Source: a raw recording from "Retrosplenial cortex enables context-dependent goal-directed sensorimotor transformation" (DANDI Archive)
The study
Thirsty head-fixed mice lick for water after a brief whisker deflection, rewarded only under one of two background noises; licking after a tone is always rewarded. The authors image dorsal cortex and, in some sessions, aim a blue laser at one site per trial to excite inhibitory neurons, asking how context changes activity from sensation to movement.

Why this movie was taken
One of many laser sessions, not chosen for its content. Awake mouse PB185 (VGAT-ChR2 inferred), left dorsal cortex through the skull, jRGECO1a (brighter: more population calcium; blood volume also alters brightness). One dF/F panel, -3.1% black to +8.8% white; anterior right, lateral up, midline at bottom; top right corner outside the brain. Pixels 27.8 µm, enlarged 2x; 0.1 s per frame (5 averaged), no haemodynamic or motion correction. Four 5 s trials are joined, jumping at 5, 10 and 15 s. Pink noise (whisker unrewarded); no lick responses; other movements unlisted. Whisker deflection 6.0 s; other trials no stimulus. Laser 1-2, 6-7 and 16-17 s at a control site off the left edge; 11-12 s at x 16%, y 31%. A bright spot under the laser is artefact. Approximate atlas positions (x, y %): whisker S1 (36,42), S2 (34,26), whisker M1/M2 (70,81), retrosplenial (43,90).

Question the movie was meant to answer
Does cortical fluorescence change around the whisker deflection or laser periods, where and when, and how does it vary otherwise?

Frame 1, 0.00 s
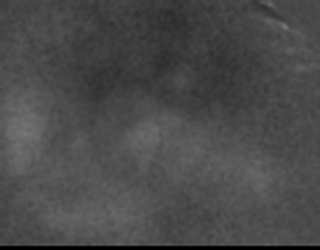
The dorsal cortex of an awake mouse is seen here through the skull, with each pixel pooling jRGECO1a calcium signal from many neurons and their processes. Normally a whisker deflection reaches whisker S1 and S2 through brainstem and thalamus, and activity then spreads to whisker motor cortex. Whether the mouse licks depends on context, and in this pink noise the whisker goes unrewarded. The experiment will deflect the whisker once and aim a blue laser that, where it reaches ChR2-expressing inhibitory neurons, should make them release GABA and silence nearby excitatory cells. Three of the four laser periods target a control site.

For now, with no stimulus or laser, the cortex is in an uneven spontaneous state. Fluorescence is about 1-2% above baseline in posterior cortex, probably visual areas, in a patch medial and anterior to whisker S1, probably limb or trunk somatosensory cortex, and weakly toward medial frontal and retrosplenial cortex. Lateral cortex, including S2 and the edge of whisker S1, sits at or slightly below baseline. This pattern could reflect ongoing activity linked to arousal or posture, but blood volume may contribute, and the paired dark and bright line at the anterolateral brain edge suggests slight movement. One frame cannot separate these.

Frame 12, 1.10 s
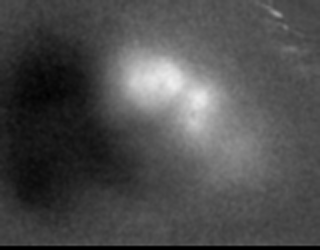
Before the laser, sensorimotor cortex fires in brief bursts without any stimulus. Activity rises by 0.2 s in a band at tongue/jaw S1's approximate position, reaching into tongue/jaw M1. At 0.3 s it jumps posterolaterally to a focus of nearly 8% just anterolateral to whisker S1, which spreads toward S2 by 0.4 s and is gone at 0.5 s. The band then surges to nearly 8% at 0.7 s and collapses by 0.9 s. Such rapid swings are too fast to be mainly blood volume; unlisted jaw, face or limb movements probably drive them.

At 1.1 s, just after laser onset, two foci reignite in and just behind this band while posterior cortex, including probable visual areas, falls below baseline to about -3%. Posterior activity had already faded by 0.8-0.9 s, so spontaneous quieting contributes, but the fall deepens on the side nearest the off-field control site. Scattered light recruiting inhibitory neurons is possible, as is an optical effect. The anterior rise resembles the earlier bursts, so it need not be laser-evoked.

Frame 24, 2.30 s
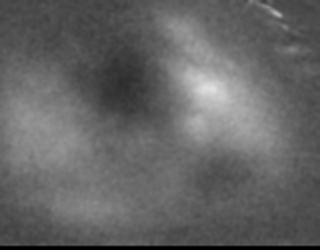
Sensorimotor cortex keeps bursting, switching between two spatial patterns. After a lull at 1.3 s, the tongue/jaw band is active at 1.4-1.6, 1.9-2.0 and 2.3 s, reaching 7-8%. A compact focus farther back, between tongue/jaw and whisker S1, dominates at 1.7 and 2.1-2.2 s. A weaker focus joins at whisker S1 at 1.6 s and near the S1/S2 border at 1.9 s; by 2.3 s this region is slightly below baseline. At 1.8 s nearly all of this activity stops together, for about 0.1 s. Alternation continues after laser offset, and the brain edge shifts at 2.1 s, so repetitive jaw, face or limb movement is a likely driver.

Posterior cortex stays suppressed while the laser is on. The dip spreads medially past -3.1% at 1.5 s and again at 1.8 s. Medial posterior cortex recovers between these troughs, but posterolateral cortex nearest the control site remains below baseline until 2.1 s and is above it by 2.2 s, just after offset. That timing favours scattered light recruiting local inhibition, which can silence cortex more than a millimetre from the light in VGAT-ChR2 mice (PMC6892606). The strong fluctuation argues against a steady optical offset, though behaviour or blood volume may contribute.

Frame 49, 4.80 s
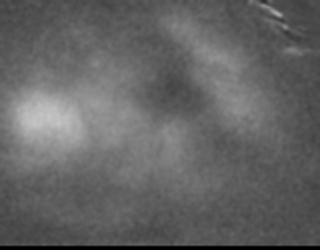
Spontaneous activity moves out of the tongue/jaw band and into whisker S1 and probable visual cortex, with no whisker deflection or laser on. The band fades at 2.6 s, when whisker S1 dips to about -2%, then bursts again to about 6% at 2.9-3.0 s, joined at 3.0 s by a focus just anterolateral to whisker S1. By 3.3 s the band is near baseline. Whisker S1 and its border with S2 now surge repeatedly: nearly 6% at 3.4 s, over 6% at 3.9 s and, after collapsing at 4.1 s, nearly 8% at 4.5 s, then fading over 0.3 s. Rises this fast point to neuronal calcium rather than mainly blood volume. Self-generated whisking or whisker contact is a likely driver. Cortex just anterior and medial sits near or below baseline at 4.2-4.4 s, perhaps through local inhibition.

Probable visual cortex follows a slower course, staying raised apart from a brief dip at 3.0 s and peaking near 6% at 4.7-4.8 s as whisker S1 fades and the anterior band partly returns. Arousal may contribute, as may blood volume. Since whisker S1 can surge unprompted, its later response must be judged by timing.

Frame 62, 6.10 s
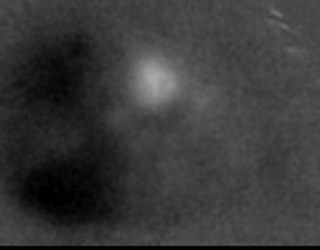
In this new trial (the recording jumps at 5.0 s, so the change from 4.8 s is not continuous), the cortex is already active before the whisker moves. The tongue/jaw band peaks near 7% at 5.2-5.4 s, and whisker S1 reaches about 5% at 5.8 s. By 5.9 s activity spans the band, whisker S1 and posterior cortex, forming an arc.

This arc collapses at 6.0 s, in the first 0.1 s after deflection and laser onset. By 6.1 s a compact focus of about 5% has risen afresh anterolateral to whisker S1, where activity had just fallen below 1%, so it is not residual. Whisker S1's own approximate position instead sinks just below baseline. The focus could be a whisker-evoked response if the alignment is off, but a neighbouring face representation driven by movement fits its place better; scattered light may also have damped whisker S1. Whisker motor cortex shows no clear rise yet.

Posterior cortex falls past -3.1% in lateral and medial lobes. This second drop after control-laser onset strengthens the scattered-light explanation, though whisker-evoked inhibition or a behavioural change could contribute.

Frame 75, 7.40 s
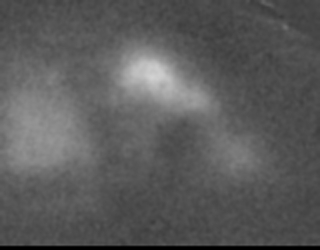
The cortex goes back to the rhythmic bursting seen in the first trial instead of showing one whisker-evoked wave. At 6.2 s the focus anterolateral to whisker S1 grows to nearly 8% and spreads through tongue/jaw S1 into tongue/jaw M1. In mice trained to delay licking, a whisker stimulus instead briefly suppresses orofacial cortex (PMC8285666), so this spread looks more like face or jaw movement. It collapses by 6.3 s as medial cortex drops past -3.1%, then returns at 6.4-6.5 s at about 7%, nearer whisker S1, with weaker foci stepping toward frontal motor cortex. Whisking or face movement, possibly triggered by the stimulus, is likelier at this delay than a first sensory volley.

After a deep trough at 6.7-6.8 s spanning posterior cortex and whisker S1, the tongue/jaw band rebuilds, peaks at 7.2 s and activity concentrates posterolaterally by 7.4 s. Posterior suppression waxes and wanes, so a steady optical offset cannot explain it alone. Near the control site it never lifts during the laser: it is still about -2.5% at 7.1 s, ends at 7.2 s and overshoots to about 3% by 7.4 s, consistent with release from light-driven inhibition and rebound.

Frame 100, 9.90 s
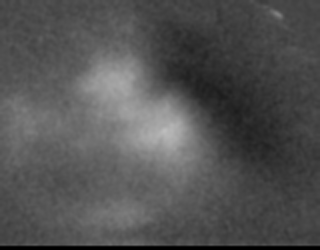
Activity passes back and forth between anterior face cortex and whisker S1, well after the deflection and the laser have ended. The focus in probable face S1, anterior to whisker S1, reaches nearly 9% at 7.8 s, moves into the tongue/jaw band at 7.9 s and collapses by 8.1 s, leaving a small focus at whisker S1's approximate position. At 8.5-8.6 s the band fires at about 7% while whisker S1 dips; by 9.0-9.1 s this reverses. Whisker S1 and cortex toward S2 then stay strongly active from 9.2 to 9.8 s, exceeding 8.8% at 9.6-9.8 s, while the band sits near or below baseline and weak activity extends toward whisker M1/M2. Sustained whisking or whisker contact could drive this, with local inhibition sharpening the contrast. At 9.9 s it fades and includes probable limb S1. These surges exceed the 6.1 s focus, so size alone cannot mark a whisker response.

Posterior cortex falls to about baseline at 7.9 s, climbs to about 8% at 8.9 s and then declines gradually, while a medial patch near retrosplenial cortex appears at 8.6 s. A peak nearly 2 s after offset makes brief post-laser rebound a poor explanation; arousal or blood volume probably contributes.

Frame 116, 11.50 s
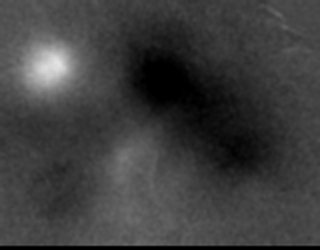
In this new trial, which starts at 10.0 s and so does not continue from 9.9 s, activity moves from posterior, probably visual, cortex into whisker and face sensorimotor cortex without any whisker deflection. Posterior cortex surges past 8.8% at 10.3 s and fades by 10.6 s, as a focus just anterior to whisker S1 swells beyond 8.8% (10.5-10.7 s) and then covers whisker S1 at about 7%. A weaker patch lateral to whisker M1/M2's approximate position peaks with it, as if sensory and motor areas were recruited together, probably by self-generated whisking or face movement.

With the laser on, its artefact hides the targeted posterolateral cortex. Whisker S1, already declining, drops from about 4% to near baseline by 11.1 s. Cortex medial to the target, at 2-3% before onset, falls to about -1% at 11.2 s, rises above baseline at 11.4 s and is below it again by 11.5 s. Local GABA release could hold it down, but this brief recovery and similar dips after both control onsets prevent attribution to the target. The tongue/jaw band reaches about 5% at 11.2 s, then plunges past -3.1% by 11.5 s. Being active 0.2 s into the laser, it was probably not silenced directly; burst termination or a network effect is likelier.

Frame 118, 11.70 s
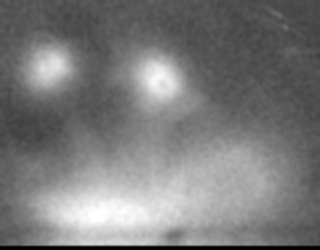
The cortex switches abruptly from suppression to joint activation of probable face S1 and a midline network, with the laser still on. The anterolateral band only partly recovers by 11.6 s, its part nearest whisker S1 first. By 11.7 s a focus there, in probable face S1 just anterior to whisker S1, reaches about 8%, and tongue/jaw S1 rises to about 3%. The band's trough therefore reflects a brief pause between bursts better than sustained laser silencing, and renewed face movement probably drives the rebound.

Medial posterior cortex dips to about -3% at 11.6 s. Within the next 0.1 s a strip along the midline, probably retrosplenial cortex, surges to nearly 9%, with a broader rise of about 5% reaching whisker M1/M2 and medial frontal cortex. Retrosplenial cortex and secondary motor cortex are reciprocally connected (PMC12014379), so shared input or a change in arousal or movement could recruit them together. The size and speed favour calcium over blood volume alone, but large vessels run along the midline and movement can change brightness there quickly, so part of the surge may not be neuronal. Release from inhibition could contribute, but one occurrence cannot link it to the laser.

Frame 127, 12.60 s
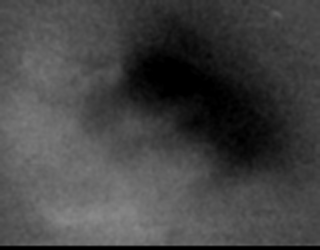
The midline network proves to act in bursts: probable retrosplenial cortex falls by more than half at 11.8 s, is near or below baseline at 12.0 s, and returns to about 3-4% at 12.2-12.3 s. Posterior cortex medial and anterior to the laser target drops to about -2 to -3% at 12.0 s, while probable face and tongue/jaw S1 are active again as paired foci of about 4% and activity extends toward motor cortex. By 12.2 s, just after laser offset, posterior cortex is above baseline and a band in probable limb S1 is active. Release from local inhibition fits, as posterior cortex also recovered just after both control lasers, but it had made brief recoveries during this laser too, so spontaneous switching may contribute. The weak spot lingering at the target until about 12.4 s could be a laser ramp-down or rebound firing.

A small focus at whisker S1 appears briefly at 12.4 s, as the anterolateral face and tongue/jaw band quiets. The band sinks past -3.1% by 12.6 s, long after offset. Direct silencing therefore cannot explain this trough; a pause in face movement or post-burst inhibition is likelier.

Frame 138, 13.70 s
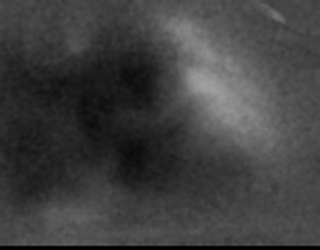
The cortex ends the pause in its anterolateral band and then splits into opposite states, without laser or whisker deflection. The band is back near baseline at 12.7-12.8 s as posterior and medial cortex rise. A small focus appears at tongue/jaw S1's approximate position at 13.0 s, reaches about 5% at 13.2-13.5 s, then elongates along the whole band by 13.7 s. The spread from one focus suggests renewed mouth or face movement recruiting neighbouring body representations.

Probable visual cortex, just behind whisker S1, is co-active at 3-4% until 13.5 s, with weaker foci near S1/S2 at 13.2-13.3 s. Whisker S1 and probable limb S1 fall first, the whisker border reaching nearly -3% at 13.6 s, and posterior cortex follows to about -2% at 13.7 s. This collapse comes 1.7 s after laser offset, so an abrupt posterior fall by itself need not be light-driven; what set the control-laser periods apart was suppression near the site lasting until offset. Behaviour-linked network inhibition or withdrawn input is plausible here; slight brain-edge movement cannot easily explain opposite regional changes.

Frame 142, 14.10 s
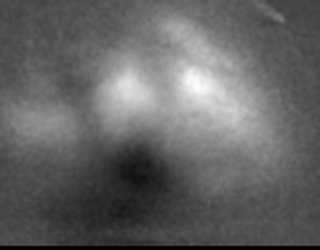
Tongue/jaw and whisker cortex now fire together after another brief pause, with no laser or whisker deflection. The anterolateral band falls below baseline at 13.8 s, while a trough near -3% spreads from probable limb S1 toward motor cortex. By 13.9 s activity bridges probable face S1 and tongue/jaw S1, with two foci of about 6%. It concentrates at tongue/jaw S1's approximate position at 14.0 s, and by 14.1 s two foci stand well apart: tongue/jaw S1 at nearly 9%, and one of about 7% slightly anterolateral to whisker S1's approximate position. Combined mouth movement and whisking is a likely driver. This co-activation means that the alternation I described at 9.9 s is not obligatory. The second focus lies nearer whisker S1 than the one at 6.1 s did, so the two may be different face representations.

Probable visual cortex rises twice, at 13.8 s and again at 14.1 s. Probable limb or trunk S1 stays near -2%, perhaps through lateral inhibition or withdrawn input; its contrast with active neighbours argues against uniform movement or blood-volume change.

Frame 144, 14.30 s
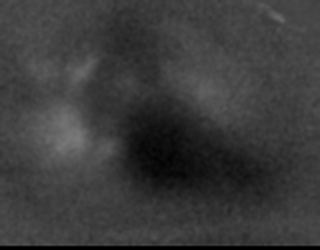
Tongue/jaw and whisker cortex end their joint burst almost together, while activity persists behind them in probable visual cortex. Tongue/jaw S1 falls from nearly 9% to about 2-3% by 14.2 s, and the whisker focus from about 7% to about 3%. Visual cortex instead peaks at 4-5% then, and stays 2-3% above baseline at 14.3 s, so it is not simply following the burst. The end of a mouth or whisker movement could withdraw drive from both foci.

The trough in probable limb or trunk S1 recovers medially and posteriorly but, by 14.3 s, deepens to about -3% and extends toward motor cortex. Post-burst inhibition or withdrawn input is plausible, and no laser or deflection is present.

I leaned too heavily on speed as evidence for calcium: losing most of the signal within 0.1 s outpaces the half-decay of 0.11-0.18 s measured for jRGECO1a in transgenic mice (PMC6181368), so movement or another optical contribution may sharpen these falls.

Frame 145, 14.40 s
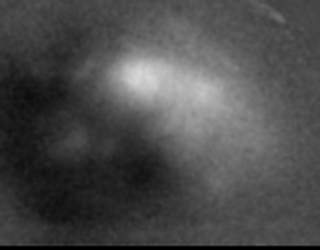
Face and tongue/jaw cortex reignite just 0.2-0.3 s after their joint burst with whisker cortex ended, while posterior cortex shuts down. The larger focus, anterolateral to whisker S1 and close to the one active at 14.1 s, climbs from about -1% to 7%. A second focus, at tongue/jaw S1's approximate position, reaches nearly 6%. The balance has thus reversed since 14.1 s, when tongue/jaw S1 was the stronger. Activity also reaches medially toward motor cortex, where the trough at 14.3 s gives way to about +2%, so renewed face or mouth movement probably recruits sensory and motor areas together.

Probable visual cortex loses its persistent activity, falling to about baseline amid surroundings near -2%, and suppression remains in probable limb or trunk S1. Withdrawn input or behaviour-linked inhibition could explain this, though blood volume or movement may contribute. Twin anterior foci with a posterior drop also appeared at 1.1 s. Their recurrence without laser shows that this pairing can arise by spontaneous network switching, although that does not explain why the earlier posterior drop lasted until its laser ended.

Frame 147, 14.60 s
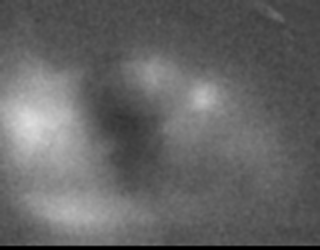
Posterior cortex flips from suppression to activation within 0.1-0.2 s, while the face burst breaks up in front of it. Probable visual cortex rises from about -2% to 5% at 14.5 s and 7% at 14.6 s, centred farther posterolaterally than its earlier weak focus. A strip toward the midline, probably posterior retrosplenial cortex, rises with it to nearly 5%. Retrosplenial and visual areas are known to be connected (PMC12014379), so shared input linked to arousal or movement could recruit both; rebound from inhibition is also possible, and movement or blood volume may add to the signal.

Probable face S1, anterolateral to whisker S1, peaks near 8.5% at 14.5 s and more than halves by 14.6 s, as a compact focus returns at tongue/jaw S1, perhaps marking the next phase of mouth movement. Whisker S1 and probable limb S1 lie between these active regions and are close to baseline by 14.6 s, limb S1 having lifted from about -2% at 14.4 s.

A posterior dip followed by a midline surge also occurred at 11.6-11.7 s. Its recurrence 2.5 s after laser offset weakens laser-release explanations there and at 12.2 s.

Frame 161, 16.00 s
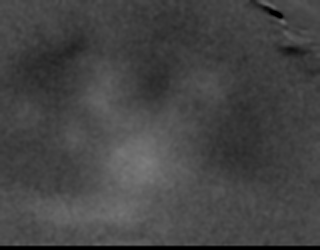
The cortex swaps its active network at the end of the third trial, then repeats similar switching in a new one. By 14.8 s probable visual and retrosplenial activity has collapsed, while tongue/jaw S1 and face S1 beside it fire together at 6-7% and limb/trunk S1 emerges from its trough.

In the new trial, which starts at 15.0 s, face S1 is already near 6-7% at 15.0-15.1 s. Activity then extends toward tongue/jaw S1 as probable visual cortex joins, reaching about 5% at 15.5 s. At 15.8 s posterior cortex dips below baseline for about 0.1 s and a focus appears anterolateral to whisker S1, without deflection; whisking or face movement is a likely driver.

Posterior cortex is back at 1-2% by 15.9 s. At 16.0 s, in the first 0.1 s of the control laser, it falls to slightly below baseline and both sensorimotor foci, already weakening, collapse, leaving about 2% in limb/trunk S1. This drop therefore starts with the laser, as the earlier ones did, though the brief dip at 15.8 s shows that posterior cortex can also fall unprompted. Edge movement may contribute.

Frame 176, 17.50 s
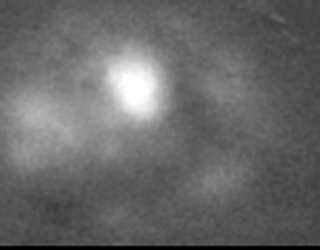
Whisker and face cortex burst again without any deflection, while posterolateral cortex stays suppressed through the control laser and rebounds after it. It drops to about -2% by 16.1 s, although at 16.2 s a focus in probable visual cortex and another of about 5% near whisker S1 are active beside it. This resembles 6.1 s, so neither a sensory focus nor a posterior drop requires deflection.

Suppression engulfs whisker S1 at 16.4-16.5 s as activity moves into the tongue/jaw band, which falls silent at 16.7 s and is active again by 17.0 s. By 17.2 s, just after offset, the pattern reverses: posterior cortex rises and the band sinks. A focus beside whisker S1 then swells past 8.8% by 17.5 s, with weak activity just lateral to whisker M1/M2, probably reflecting whisking or face movement.

Posterolateral cortex nearest the site stays below baseline from 16.1 to 17.0 s and crosses it at 17.1 s. It did the same, with recovery only just after offset, in both earlier control periods. Three repeats favour scattered light recruiting inhibition; an optical effect or coincident behaviour remains possible. Anterior switching continues meanwhile, and the brain edge shifts by 16.8 s.

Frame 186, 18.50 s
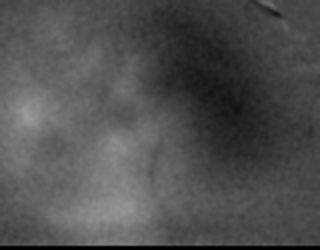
Activity shuttles again between whisker/face S1 and the anterior face/forelimb band, then moves toward medial cortex, with no laser or whisker deflection. The focus beside whisker S1 drops from past 8.8% to about 2% by 17.7 s as the band rises to about 4%. By 18.0 s the focus returns, then grows across face S1 to nearly 6% at 18.3 s, while the band sinks below baseline. Alternating whisking and face movement is a likely driver, perhaps with local inhibition.

At 18.5 s this burst collapses, the band's trough deepens to about -2%, and probable limb/trunk S1 and retrosplenial cortex rise to 2-4%. Medial cortex lateral to retrosplenial was near -2% at 18.0 s, so it has reversed. The brain edge shifts at 18.5 s, so body movement may both recruit these areas and distort the signal.

Probable visual cortex peaks near 6% at 18.0 s, a full second after laser offset, and stays raised in part. Brief release from inhibition alone explains this poorly; arousal or blood volume probably contributes.

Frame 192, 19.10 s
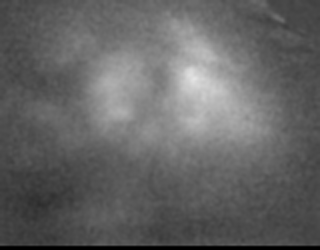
The anterolateral band rebounds from its pause and whisker S1 joins it, about 2 s after the laser ended and with no deflection. The band's trough first deepens to nearly -3% at 18.6 s and largely lifts within 0.1 s. Two small foci appear by 18.8 s near tongue/jaw S1's approximate position, then merge and recruit the whole band, which peaks near 7% at 19.0-19.1 s. The brain edge shifts at 18.8-18.9 s, as the band ignites, so a movement probably drives the burst, though motion may also distort the signal.

At and just behind whisker S1, a patch grows to 4-5%. A gap between it and the band, within probable face S1, stays near baseline until 19.0 s and then fills, suggesting temporary lateral inhibition or later recruitment of another face representation.

Retrosplenial activity is mostly gone by 18.7 s and probable visual cortex fades more slowly, while a posterolateral patch at auditory cortex's approximate position peaks at nearly 4% at 18.8 s. Medial posterior cortex ends only slightly below baseline, at about -1%, a small change compared with the drops during the control lasers.

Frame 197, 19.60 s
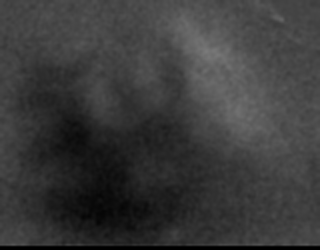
The cortex hands activity from the anterolateral band back to whisker S1, then quiets almost everywhere behind the band, with no laser or deflection. The band halves by 19.2 s and is near baseline by 19.3 s, while a patch persists across whisker S1 toward S2. At 19.4 s this patch holds two foci, one at whisker S1's approximate position and a stronger one anterolateral to it. The anterolateral focus is lost by 19.5 s as a trough of about -1% opens beside it in probable face S1, but whisker S1 stays near 3%. Continued whisking after face movement stops could explain this, with local inhibition shaping the border.

By 19.6 s whisker S1 collapses as the band weakly returns, and medial posterior and retrosplenial cortex plunge to nearly -3%, erasing a faint rise in posteromedial cortex. Posterolateral cortex dips less, to about -1%. The brain edge barely shifts, so behaviour-linked inhibition or withdrawn input is plausible, though blood volume may contribute. This trough comes 2.6 s after laser offset, so deep medial troughs need no light; it is centred differently from the suppression near the control site, which was deepest posterolaterally.

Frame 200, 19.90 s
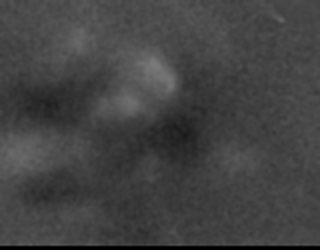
Whisker and face S1 reignite together within 0.1 s, with no laser or deflection, so the whisker S1 collapse at 19.6 s was a pause rather than the end of its activity. At 19.7 s paired foci reach about 4%, one near whisker S1's approximate position and one anterolateral to it in probable face S1, as posterior cortex largely recovers. At 19.8 s only whisker S1 persists, while a trough near -3% runs from the medial side of the anterolateral band through probable limb S1 toward motor cortex. By 19.9 s face S1 weakly returns, with the trough shrunk to limb S1 and a patch active in probable visual cortex.

A weak focus lateral to whisker M1/M2 appears with face S1 at 19.7 and 19.9 s but not at 19.8 s, suggesting shared sensorimotor recruitment, probably by rhythmic whisking or face movement, although motion could sharpen such flicker.

Such unprompted surges leave the single deflection at 6.0 s without a distinctive response. Brief posterior dips also occur without laser, but only the three control periods held posterolateral cortex down until the light ended, so a light effect there is likely even though its mechanism is unresolved.

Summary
The dorsal cortex of this awake mouse keeps switching between networks, mostly without external stimulation. jRGECO1a reports pooled neuronal calcium, with possible blood-volume and movement contributions. Whisker S1, probable face S1 and an anterolateral tongue/jaw band repeatedly burst and pause, sometimes alternating (8.6-9.8 s), sometimes together (14.1 s). Self-generated whisking, face and mouth movement are likely drivers but were not recorded here. Probable visual cortex often follows a slower course, peaking at 8-9% at 8.9 and 10.3 s, perhaps with arousal.

After deflection with control laser (6.0 s), an existing arc of activity collapsed within 0.1 s. A new focus of about 5% rose anterolateral to whisker S1 at 6.1 s, spread into tongue/jaw cortex at 6.2 s and returned at 6.4-6.5 s. In each control laser period, posterolateral cortex nearest the site stayed below baseline until the light ended (averaging about -2%, against +2% otherwise). During the on-cortex laser (11-12 s), face S1 bursts continued, the band paused and recovered, and a midline burst peaked at 11.7 s. The cortex was still switching at 19.9 s.

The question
Partly. The clearest event-locked change is the posterolateral suppression in all three control laser periods, ending 0.1-0.2 s after offset. Drops at 13.7 and 19.6 s without light were brief or centred medially. Scattered light recruiting inhibition is likely; strong fluctuation argues against a steady optical effect, and the known light artefact brightens rather than dims. Other control-site trials in this dataset show it often but not always, so behaviour still matters. At the on-cortex target, artefact hides the tissue; nearby cortex fell but briefly recovered at 11.4 s. No distinctive whisker response is visible: whisker S1's atlas position fell from about 4% to just below baseline by 6.1 s, no clear whisker motor rise followed at once, and foci where the 6.1 s one lay also occur unprompted (0.4, 11.7 s). Spontaneous variation is large: bursts exceed 8.8%, and troughs pass -3.1%. One deflection, paired with laser, allows no averaging or context comparison.

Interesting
1. A weak focus lateral to whisker M1/M2's position often accompanies face S1 activity (7.4, 19.7, 19.9 s) and is absent at 19.8 s; over the clip the two signals correlate at about 0.7, partly through shared widespread changes. It could be a linked sensorimotor representation. Moderately sure of the pairing, unsure of its cause; test by seed correlation across trials with face video, then silence either area.

2. A brief midline burst, probably retrosplenial, follows a posterior dip twice (11.6-11.7, 14.4-14.6 s), spreading toward medial frontal cortex the first time. It could be a network transition linked to movement or arousal. Low confidence from two events, because a calcium-insensitive mouse in this dataset also shows midline changes of up to 3% in 0.1 s; test with pupil and body tracking, haemodynamic correction and electrode recordings.

3. Posterior cortex and the anterior band sometimes take opposite states without laser (9.0-9.4, 13.7 s), but not always: both are raised at 7.4 s. This could reflect changing coupling between movement and visual networks rather than fixed inhibition. Moderately sure of the pattern; test with motion-corrected recordings, behaviour regression and calcium-insensitive reporter controls.

